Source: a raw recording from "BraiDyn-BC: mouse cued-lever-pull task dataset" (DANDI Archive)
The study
25 mice were imaged across the dorsal cortex over 15 sessions of learning to pull a lever with the right forelimb after a tone for water. They were also imaged at rest and, after training, under anaesthesia with sensory stimulation.

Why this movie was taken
It is one of many routine recordings, not chosen for what it shows and possibly uneventful. Male mouse VG1-GC#63 (VGluT1-Cre::Ai162, 176 days old) is awake, head-fixed and satiated, after the day 1 task. No tones or rewards are given; the lever is free to pull. GCaMP6s in excitatory neurons reports population calcium activity through the intact skull, not single cells. Left panel: blue-excited fluorescence, fixed contrast. Right panel: blue minus violet dF/F, brighter = more active, relative to each pixel's 25th percentile in this clip, -4.3% (black) to +36.5% (white); some blood-flow signal remains on vessels. Olfactory bulbs are at top, visual cortex at bottom, left hemisphere on the left. The 59.4 s excerpt has 199 frames, each averaging 9 raw frames (about 0.3 s). Scale not recorded. Logged: about 20 lever pulls throughout (longest 35.0-36.1 s), lick contacts at 25.8-26.0 and 58.3-58.8 s, and load-sensor body movement in 2 s bins (0.1-1.8 times session average).

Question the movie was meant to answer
How does cortex-wide activity vary in space and time at rest, and does it relate to spontaneous movements?

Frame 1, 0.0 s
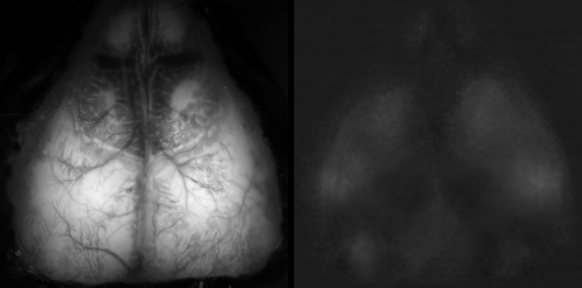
The dorsal cortex of an awake mouse lies under intact skull, with both hemispheres flanking the superior sagittal sinus and the olfactory bulbs in front. Its VGluT1-expressing excitatory neurons carry GCaMP6s, which brightens when calcium enters through voltage-gated channels during spiking and through synaptic receptors. Each pixel pools many cell bodies and much neuropil, and the sensor's slow decay smooths activity over roughly a second. Raw fluorescence also depends on expression, bone clarity and absorbing vessels, so the bright posterior cortex in the left panel does not by itself mean high activity.

In other awake mice, thalamic input, long-range and callosal connections, and arousal-linked neuromodulators tie distant areas together, and even small movements recruit much of the cortex. With tones and water absent and thirst quenched, the recording asks which patterns arise spontaneously and whether they follow lever pulls or body movement.

At the start, the cortex is fairly quiet but not silent. dF/F is modestly raised over frontolateral, probably motor, cortex and over lateral, probably somatosensory, cortex on both sides, somewhat more on the right; a small patch also stands out in left posterolateral, probably visual, cortex. Medial parietal areas stay near baseline. The rough symmetry fits coupled hemispheres, but one frame cannot show whether this activity is rising or fading.

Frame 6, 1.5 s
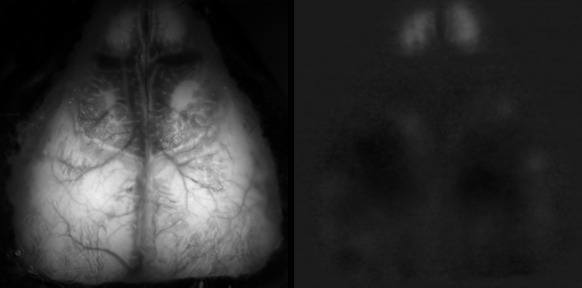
Excitatory neurons across nearly the whole dorsal cortex fired in one brief, synchronous burst. The left posterolateral, probably visual, patch strengthened by 0.3 s, then both hemispheres jumped together at 0.6 s, most strongly in frontal, probably motor, and lateral and posterior cortex. Activity fell more slowly, to baseline or below by 1.5 s. The left patch may have led, but 0.3 s sampling cannot establish an origin.

Paired zones in medial parietal or trunk/hindlimb somatosensory cortex rose only about half as much in dF/F (roughly 10% against 22% in motor and visual cortex). Resting fluorescence there is about twice as high, so dividing by a bright baseline may explain part of this gap. The olfactory bulbs peaked later and remain active, so this is not simply a change in illumination. The bulb signal probably comes from mitral and tufted cells or cortical feedback axons, perhaps during sniffing.

A lever pull is logged at 0.6 s, within the burst frame. Movement or an arousal surge could recruit this much cortex through thalamic and neuromodulatory input, or the discharge itself could have jerked the limb. Some other GCaMP6 transgenic lines produce similarly abrupt, interictal-like events (PMC5604087), so one coincidence does not settle the cause.

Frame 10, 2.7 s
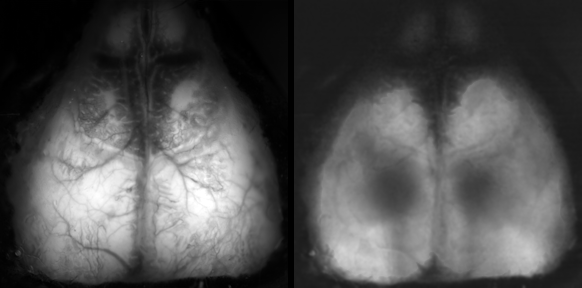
Excitatory neurons fire a second cortex-wide burst, about 2 s after the first. Before it, visual cortex on both sides fell below baseline (1.8-2.1 s), while small right frontal and lateral foci came and went. Such a trough could reflect afterhyperpolarization and lost recurrent excitation, or residual absorption from the blood-flow response to the first burst.

By 2.4 s, frontal, probably motor, and midline, probably retrosplenial, cortex rose modestly while much of visual cortex was still low. By 2.7 s both hemispheres were strongly active, with posterolateral visual cortex now strongest. This frontal and midline lead argues against a fixed left visual origin.

The bulbs faded as cortex surged, so they are not simply following it. The parietal gaps again match the brightest resting fluorescence, consistent with a baseline effect on dF/F, although weaker local firing is also possible. No lever pull is logged near this burst and body movement is below average (0.6), so the abrupt repetition keeps interictal-like discharge plausible; facial movement would go unrecorded.

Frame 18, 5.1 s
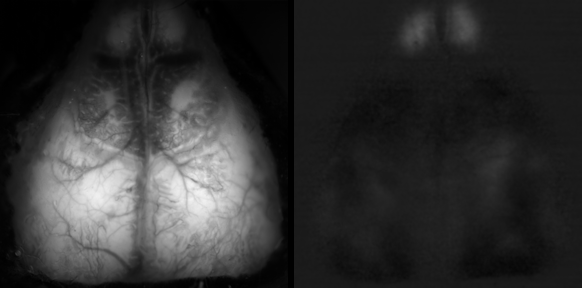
Excitatory neurons fire a third bilateral burst, this time led and dominated by frontolateral, probably motor, cortex. The second burst holds until 3.0 s and is almost gone by 3.6 s, leaving weak frontal foci on both sides. By 3.9 s these same areas surge, reaching the top of the display range on the right, while visual cortex rises only modestly. Activity then recedes, lingering in right parietal or somatosensory cortex at 4.8 s, and by 5.1 s frontal and posterior cortex are at or below baseline.

The shift from posterior to frontal dominance suggests a varying drive or starting point rather than one fixed generator. A lever pull is logged from 3.8 to 4.3 s, spanning the surge, so strong motor recruitment here fits forelimb movement and its sensory feedback. The response is bilateral, so it is not simply a left-hemisphere command to the right forelimb.

The olfactory bulbs again brighten as cortex quiets, so my remark that they do not simply follow cortex needs softening: they may follow with a delay, perhaps through sniffing or feedback.

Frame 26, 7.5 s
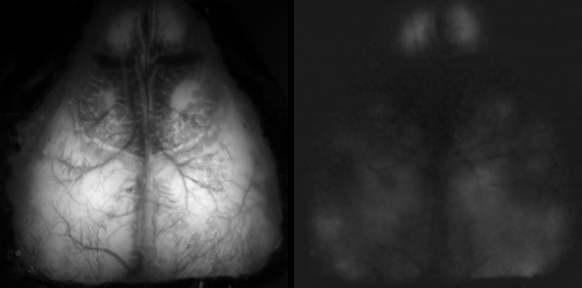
Excitatory neurons fire a fourth cortex-wide burst, and this one clearly recruits the front before the back. Frontal and visual cortex first sink below baseline (5.4 s). Frontolateral, probably motor, and lateral somatosensory areas rise weakly on both sides by 6.0 s. Motor cortex then surges and midline retrosplenial cortex joins at 6.3 s, while visual cortex stays low. At 6.6 s the whole dorsal cortex is active, with right visual cortex among the strongest areas. Activity is mostly gone by 7.5 s, lingering in parietal and visual cortex.

The order resembles the second burst, so frontal and midline areas may often recruit posterior cortex through long-range connections; a shared thalamic or arousal drive arriving unevenly is equally possible. A lever pull is logged at 6.7 s, after the frontal rise, which would fit motor preparation. Three of the four bursts so far (0.6, 3.9 and 6.6 s) coincide with pulls and one (2.7 s) does not, so pulls and bursts are linked but a pull is not required.

The bulbs dim before the surge and rebrighten by 7.2 s, repeating the delayed pattern. Medial parietal cortex takes a full share this time, so its weaker response in earlier bursts is not a fixed property of the area.

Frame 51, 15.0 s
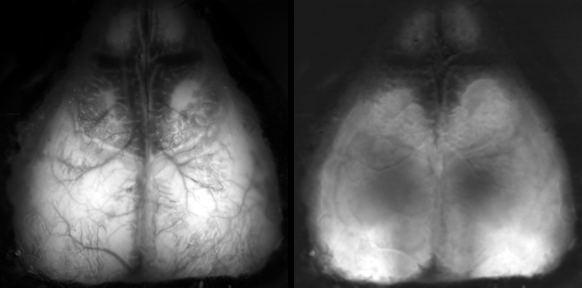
Excitatory neurons recover from a deep silence, fire two broad bursts, fall silent again and discharge a third time. By 8.4 s nearly all dorsal cortex is well below baseline, and from 8.7 to 10.2 s only weak, shifting patches appear in visual and lateral areas. At 10.5 s both hemispheres jump to about 12% dF/F, with parietal cortex holding longest, in step with a lever pull logged at 10.5 s. A second burst starts at 12.0 s and peaks at 12.3 s, again with a pull (12.1-12.4 s). By 13.8 s almost all dorsal cortex is below baseline while the bulbs are not, so illumination did not simply dim.

Small visual foci, left then both sides, appear at 14.4-14.7 s. At 15.0 s motor, lateral and midline cortex are strongly active and visual cortex nears the display ceiling, its strongest response so far. No pull is logged near this last burst, though body movement is above average in that 2 s bin. Recovery from afterhyperpolarization or synaptic depression could prime such a rebound, blood absorption may deepen the trough, and interictal-like discharge remains possible.

Medial parietal cortex joins fully in the two pull-linked bursts but reaches only a third of the visual signal at 15.0 s, so its recruitment varies. The bulbs brighten after the 10.5 and 12.3 s bursts, fitting a delayed follower.

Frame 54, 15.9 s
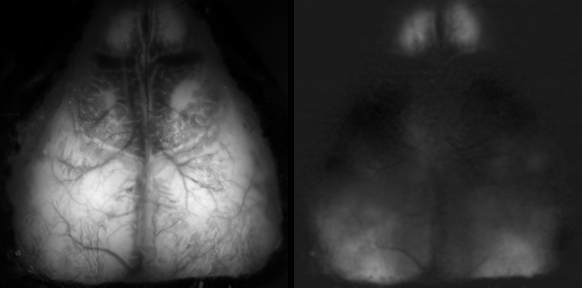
Excitatory neurons across the dorsal cortex stop their strong shared burst, and the calcium signal drains away within about 0.9 s, with frontal cortex shutting down first. Motor areas are near baseline by 15.6 s and slightly below it by 15.9 s, lateral somatosensory areas follow toward baseline, and visual cortex on both sides still holds 10-12% dF/F. Visual neurons may have fired longer, but they also started from a higher peak, so slow sensor decay could explain part of the lag. The frontal undershoot probably combines reduced firing with residual blood absorption. Two small, weak foci in right parietal or lateral somatosensory cortex (15.6-15.9 s) hint at local activity re-emerging.

The olfactory bulbs brighten by 15.3 s and stay bright as cortex falls, so the delayed pattern returns. Medial parietal cortex loses signal more slowly than motor cortex, so the parietal gaps fade as their surroundings drain; local firing there was weaker at the peak but not briefer. No lever pull is logged here, so nothing separates other movement from interictal-like discharge.

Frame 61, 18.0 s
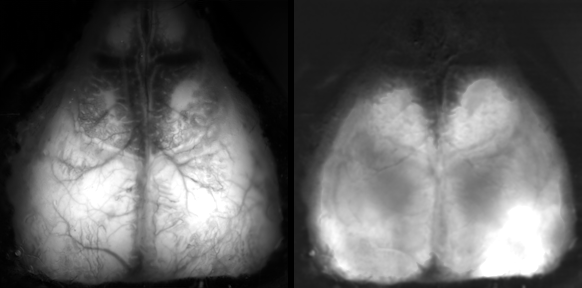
Excitatory neurons recover from a deep shared quiet phase and fire another cortex-wide burst, again front before back. Frontal and lateral areas sink furthest at 16.2-16.5 s as the last visual signal drains. By 16.8 s frontal cortex is already climbing back while lateral and visual areas reach their own low, so suppression also ends earlier in front. Motor and left lateral cortex rise weakly at 17.1-17.4 s and surge on both sides at 17.7 s. Right posterolateral visual cortex, still well below baseline at 17.4 s, starts with a narrow strip and hits the display ceiling by 18.0 s, outstripping the left.

A lever pull is logged at 17.8 s, after frontal activity had begun to build, so motor preparation may contribute to the frontal lead. Long-range input from frontal cortex or uneven thalamic drive could produce the visual lag; recovered excitability after the trough may sharpen the late visual discharge. The asymmetry suggests local gain shapes a shared event. The bulbs fade before the burst and are lowest at 17.4 s, just ahead of it, again out of phase.

The weak right foci at 15.6-15.9 s vanished, so they were not re-emerging activity that grew into this burst.

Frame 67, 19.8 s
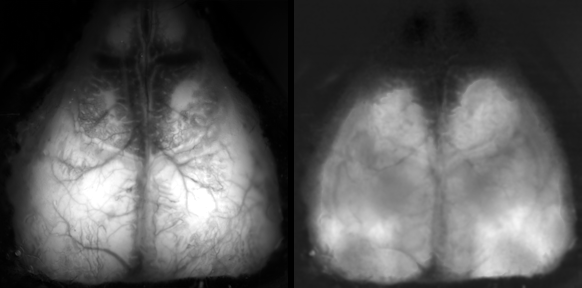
Excitatory neurons across the dorsal cortex shut down, fall into another shared quiet phase and discharge again by 19.8 s, only 1.8 s after the last burst. The sequence repeats: frontal and lateral areas sink below baseline by 18.9 s while visual cortex keeps a little signal, and medial posterior cortex is last to drain at 19.2 s. At 19.5 s motor and left lateral cortex recover weakly while posterolateral visual cortex is at its lowest; 0.3 s later visual cortex is among the most active areas. This repeated order suggests each region's suppression and recovery help set when it rejoins, though a shared drive reaching the front first would also fit.

Visual recruitment differs this time. An anterior band is strongest on both sides, while territory behind it, including part of the deepest trough, responds less. An advancing front or incomplete recovery could explain this, with the whole of visual cortex not yet recruited.

The bulbs brighten faintly as cortex falls, then dip by 19.5 s, before the surge, so the burst itself cannot trigger their dip.

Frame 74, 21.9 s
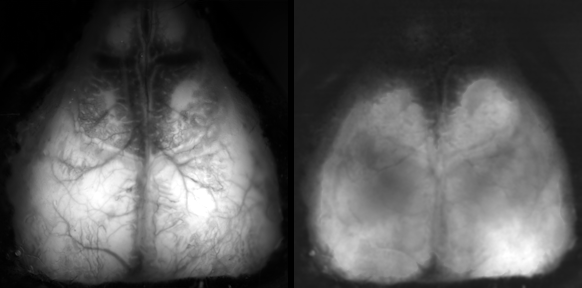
Excitatory neurons show two separable kinds of event here: a bilateral discharge confined to frontolateral cortex, then a burst across the whole dorsal cortex. The 19.8 s burst fades in place by 20.4 s without filling the weaker posterior visual territory, so my advancing-front explanation now looks unlikely. Locally reduced excitability or input fits better.

By 21.0 s frontolateral, probably motor, neurons are active on both sides, more on the right. By 21.3 s the signal strengthens and extends along lateral somatosensory cortex, while medial and visual areas stay near or below baseline. It largely fades by 21.6 s, yet the full burst arrives 0.3 s later, strongest in right visual cortex, including territory that responded weakly before. Frontal activity is therefore not enough to recruit the back immediately; visual recovery or a separate shared drive probably matters. No lever pull is logged during the frontal event, which could be motor preparation or an orofacial movement; the pull starts at 21.9 s, together with the full burst.

The bulbs stay bright throughout the frontal event and fade only with the full burst, so their dip does not always precede it.

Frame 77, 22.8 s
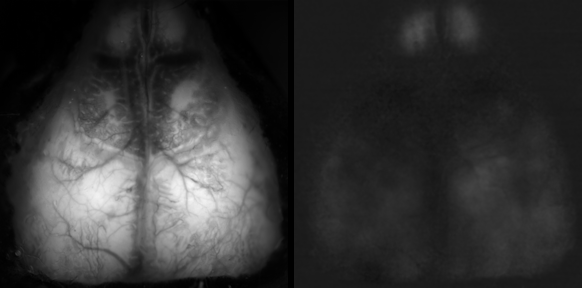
Excitatory neurons end the burst together, and the signal drains in place over about 0.9 s. The left and right hemispheres decline in parallel, most steeply between 22.2 and 22.5 s, so firing probably stopped almost everywhere at once, perhaps through afterhyperpolarization, synaptic depression or feedback inhibition. The logged lever pull ends at 22.2 s, so the loss of movement-related input could also contribute. Rising blood absorption may speed the apparent fall. Frontal cortex again empties first, dipping slightly below baseline by 22.8 s.

Right visual cortex, by far the strongest area at 21.9 s, loses its dominance within 0.6 s. The last clear cortical signal is instead a faint patch in right medial parietal or trunk somatosensory cortex, as at 4.8 s. A high visible peak therefore does not decide which region drains last, which weakens my sensor-decay explanation at 15.9 s. Neurons in this patch probably keep firing a little longer than their neighbours.

The bulbs brighten from 22.2 s, while cortex is still active, so their rise does not wait for cortical silence.

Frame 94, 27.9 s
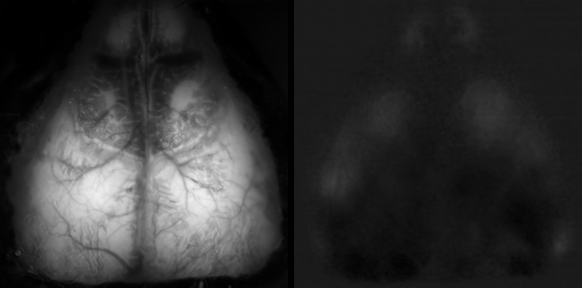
Excitatory neurons again separate front from back. From 23.4 to 24.0 s parietal and visual cortex are modestly active on both sides while frontal cortex stays low. This signal rises gradually after near-silence at 23.1 s, so it is a posterior event in its own right rather than the tail of a burst; it falls in a 2 s bin with strong body movement (1.7) and bright bulbs, and may reflect body-related sensory or arousal input. After near-silence at 24.6 s, frontolateral, probably motor, neurons fire strongly at 25.2 s while posterolateral visual cortex stays near or below baseline. By 26.1 s the front has faded and the signal is broad; by 27.0 s it persists mainly in the back.

A lever pull is logged from 25.3 to 26.0 s, in step with the frontal surge, which supports a forelimb-movement link. Logged lick contact begins at 25.8 s, after the surge, so contact cannot have triggered it, and earlier bursts lacked lick contacts, so licking is not required.

By 27.9 s visual cortex is deeply suppressed, frontolateral cortex rises weakly and the bulbs have dimmed, the configuration that preceded several bursts.

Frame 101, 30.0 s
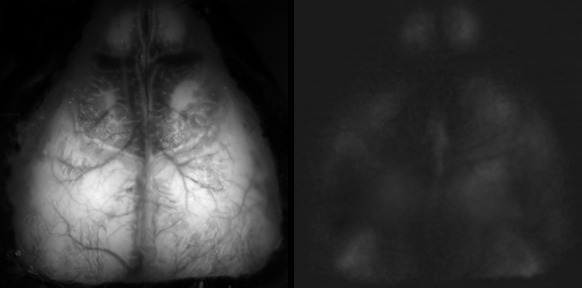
Excitatory neurons fire two events of different extent in quick succession. The quiet configuration at 27.9 s gives way within 0.3 s to a burst across both hemispheres, strongest in motor and posterolateral visual cortex, which drains in place to near baseline by 28.8 s; no lever pull is logged with it. At 29.1-29.4 s motor and lateral somatosensory neurons are strongly active again on both sides, during a logged pull (29.1-29.4 s), with smaller posterolateral visual foci, while most posterior cortex responds weakly. By 30.0 s faint patches remain, including right medial parietal cortex.

Visual cortex fired fully straight out of a deep trough, yet joined only partly when its preceding signal was not below baseline. Visible suppression therefore does not predict recruitment, weakening my recovery explanation, although lingering calcium could mask refractoriness. Different thalamic or movement-related drive probably matters too. The narrow midline signal follows the superior sagittal sinus and is most likely residual blood flow, not retrosplenial firing.

The bulbs stay dim through this frontal-dominant event, unlike at 21.3 s, and brighten as it fades.

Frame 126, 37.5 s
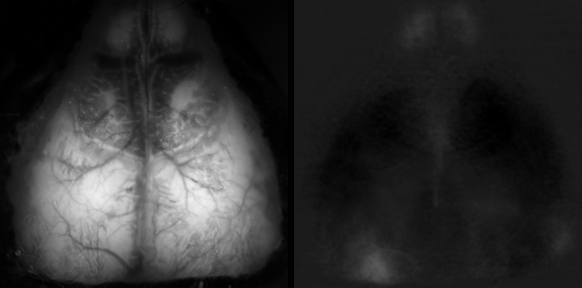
Excitatory neurons show posterior-medial, whole-cortex and frontolateral patterns here. At 31.2 s posterolateral visual cortex and medial bands, probably retrosplenial and medial motor cortex, are active on both sides while frontolateral cortex stays low. Motor cortex joins weakly by 31.8 s and the signal nearly lapses at 32.1 s, so this event did not simply grow into what follows, and front-before-back is not a general rule. The whole dorsal cortex then bursts at 32.4 s and again at 33.9 s, each time with logged pulls (32.4, 32.8 and 33.7-34.0 s).

During the longest lever pull, 35.0-36.1 s, frontolateral, probably motor, cortex surges twice, at 35.1 and 36.0 s, returning near baseline between, then broadens into parietal cortex by 36.3 s. Neurons may respond to the start and end of the pull rather than to a steady hold. The response is bilateral and slightly stronger on the right, so it is not simply left-hemisphere forelimb command. By 37.5 s frontal and lateral cortex are deeply suppressed, leaving a left visual patch.

The bulbs fall below baseline around the 32.4 s burst yet are bright with cortex at 35.1-36.3 s, so antiphase is not fixed. The narrow midline strip outlasts neighbouring cortical activity, as sinus blood-flow signal would.

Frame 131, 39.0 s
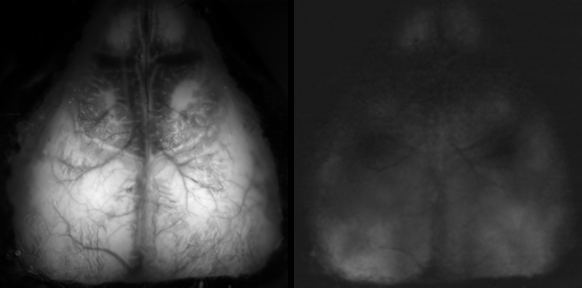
Excitatory neurons leave the deep suppression after the long pull and fire another cortex-wide burst, this time dominated by visual cortex. The left visual patch drains by 38.1 s, so it did not simply grow into the burst. Meanwhile frontal cortex recovers and faint, paired parietal patches appear, while posterolateral visual cortex sinks lowest. Within 0.3 s both hemispheres discharge and left visual cortex reaches the display ceiling. This abrupt, shared onset suggests strong recurrent recruitment or a common thalamic drive, with local gain setting the posterior peak.

By 39.0 s only weak, mainly visual signal remains, so firing was probably brief. A brief lever pull is logged at 38.4 s, within the burst frame, yet visual cortex responds twice as strongly as motor cortex. A small pull can therefore accompany a burst whose pattern is not motor-dominated, so the movement may be a by-product of the discharge as well as its cause.

The bulbs fall below baseline at 38.1 s, again before the burst. Medial parietal cortex participates evenly, but a left anterior parietal or somatosensory zone responds more weakly, suggesting locally weaker input or excitability.

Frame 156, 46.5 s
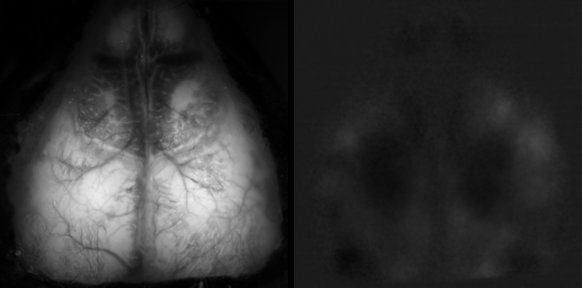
Excitatory neurons keep bursting through this interval: whole-cortex discharges peak at 40.5, 43.2-43.5 and 45.9 s, with a frontolateral event at 44.4-44.7 s. Regional lead-ins differ. A right posterior visual patch outlasts the trough at 39.6 s and strengthens by 40.2 s, and the 40.5 s burst is strongest in right visual cortex. Left lateral, probably somatosensory, cortex leads at 42.3-42.9 s, yet the 43.2 s burst is bilateral and dominated by visual cortex. Local input or excitability therefore acts alongside callosal and shared thalamic drive, and only sometimes predicts the shape of the burst.

During the frontolateral event visual cortex stays below baseline. By 45.3 s motor and lateral somatosensory neurons are active on both sides, more on the right, while medial parietal and retrosplenial cortex are low; within 0.3 s this grows into a burst with the same right frontal bias and paired parietal gaps. By 46.5 s weak frontolateral foci remain around parietal troughs, which reduced firing or blood absorption could explain.

A lever pull is logged at 40.4 s, with the first burst. None is logged for the later events, and body movement stays at about half the session average, so bursts need no pull; interictal-like discharge or unrecorded facial movement could underlie them.

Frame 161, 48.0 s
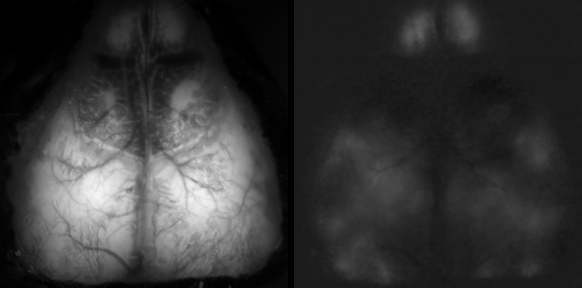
Excitatory neurons fire another cortex-wide burst only 0.9 s after the last peak, so the weak frontolateral foci and dim bulbs at 46.5 s marked a brief pause between two discharges. Within 0.3 s both hemispheres are active, most strongly in right motor and right posterior visual cortex. The right-sided bias was already present in the foci and in the previous burst, so local excitability or input probably shapes a shared event. No lever pull is logged within several seconds and body movement is below average (0.6), so this burst probably arose without forelimb movement.

The signal falls by a third by 47.1 s, to less than half by 47.4 s, and drains in place, frontal cortex first. The paired parietal zones, suppressed before the burst, respond relatively weakly at its peak, yet by 47.7 s left parietal cortex is among the brightest areas, with right lateral somatosensory cortex. Delayed recovery from suppression or longer local firing would fit this reversal.

The bulbs dip during the burst, reappear by 47.4 s and stay bright through 48.0 s, repeating the usual antiphase, possibly through sniffing or feedback.

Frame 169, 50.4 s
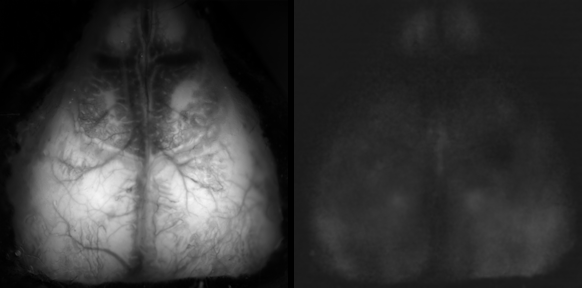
Excitatory neurons fall into a shared quiet phase after the last burst and then fire another across the whole cortex. Signal drains unevenly: by 48.9 s visual cortex is deeply suppressed on both sides, while weak frontolateral strips and a right lateral parietal focus remain. The focus fades by 49.2 s, so it did not seed the next event. The trough is easing by 49.5 s, and at 49.8 s both hemispheres jump together to about 19% dF/F, most in right posterolateral visual cortex. A brief lever pull is logged at 49.7 s, so burst and movement coincide, but 0.3 s frames cannot show which came first.

The signal halves by 50.1 s and is mostly gone by 50.4 s, leaving faint posterior activity and paired medial parietal spots. Such a fall is fast for GCaMP6s, so my early estimate of roughly one second of smoothing cannot be applied rigidly; firing probably stopped abruptly, perhaps with blood absorption steepening the drop.

A right anterior parietal or somatosensory zone is low before and after the burst but joins it almost as strongly as its left counterpart, so its suppression does not prevent recruitment. The bulbs fade before the burst and return after it.

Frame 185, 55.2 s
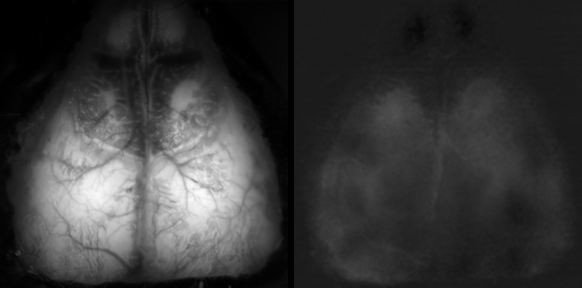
Excitatory neurons alternate between shared silence and renewed discharge. Almost all dorsal cortex is deeply suppressed at 51.0 s; at 51.9 s left parietal or somatosensory cortex recovers weakly while posterolateral visual cortex is lowest. Both hemispheres then rise weakly at 52.2 s and burst at 52.5 s, strongest in visual cortex, with paired parietal gaps, during a logged lever pull (52.4-52.8 s). By 52.8 s the signal has halved and evened out. Left visual cortex alone then holds its level until 53.4 s while motor cortex empties, so its neurons either fired longer or discharged again locally; by 53.7 s only paired posterior visual foci remain strong. Even these are nearly gone by 54.3 s, when suppression is deepest in right lateral cortex. Synaptic depression or afterhyperpolarization could end the firing, with blood absorption deepening the trough.

At 55.2 s motor cortex, stronger on the left, and lateral areas are moderately active. This could be motor preparation or the start of another burst.

The bulbs are bright with cortex at 52.8 s, stay bright as it drains, then dip below baseline by 54.9-55.2 s, a shifting phase that suggests partly independent drive such as sniffing.

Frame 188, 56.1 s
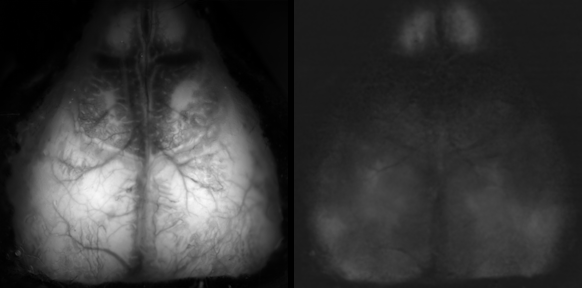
Excitatory neurons turn the moderate frontal activity at 55.2 s into another whole-cortex burst, so that activity was a lead-in. A lever pull is logged at 55.4-55.5 s, as the burst ignites, so motor preparation could explain the lead-in and movement could help drive the burst. Within 0.3 s both hemispheres discharge, most strongly in motor, lateral and posterolateral visual cortex. Right posterolateral visual neurons jump from among the weakest signals to among the highest, again showing that a low starting level does not prevent recruitment. Strong recurrent excitation or a shared thalamic drive could explain so abrupt a switch. The left motor bias of the lead-in persists at the peak, though proportionally smaller, much as the right bias carried into the 46.8 s burst, so early asymmetry may partly shape a burst.

The signal drops by roughly half by 55.8 s, and frontal cortex empties first, leaving weak paired parietal and visual signal at 56.1 s. Firing probably stopped quickly, with blood absorption perhaps steepening the fall.

The bulbs climb from below baseline to bright by 55.8 s, while cortex is still active, so their rise again does not require cortical silence.

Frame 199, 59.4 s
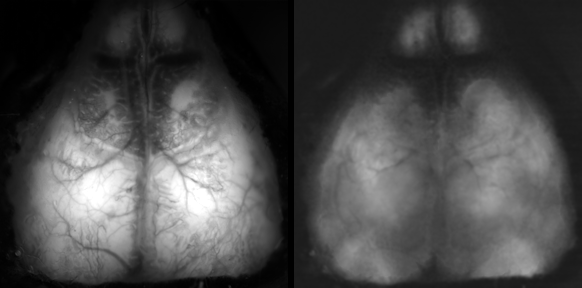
Excitatory neurons end the clip by climbing from a deep trough into strong, sustained cortex-wide activity around pulling and licking. Frontal and lateral cortex are suppressed at 56.7 s. By 57.3 s frontolateral, probably motor, neurons recover weakly on both sides while the back is lowest, and posterolateral visual cortex stays low at 57.6 s. Activity is broad at 58.2 s, strengthens in motor and lateral somatosensory cortex by 58.8 s, and remains high at 59.4 s, when parietal and posterior visual cortex are also strong. The rise is gradual, over about 1.5 s, and then holds, unlike the abrupt bursts that rise in one frame and drain.

Lever pulls (58.3 and 58.6-58.8 s), lick contact (58.3-58.8 s) and the strongest body movement of the clip (1.8) coincide with this activity. The frontal rise precedes them, so it could reflect preparation or earlier movement, while forelimb and orofacial feedback and arousal may sustain what follows. This is a better candidate for a movement-related state than the brief bursts, which may have a different cause.

The bulbs shift from below baseline to bright alongside cortex, perhaps through sniffing. The midline strip brightens at 58.5-58.8 s together with surface veins beside visual and motor cortex, then fades while cortex stays active, so it is residual blood flow in the sinus.

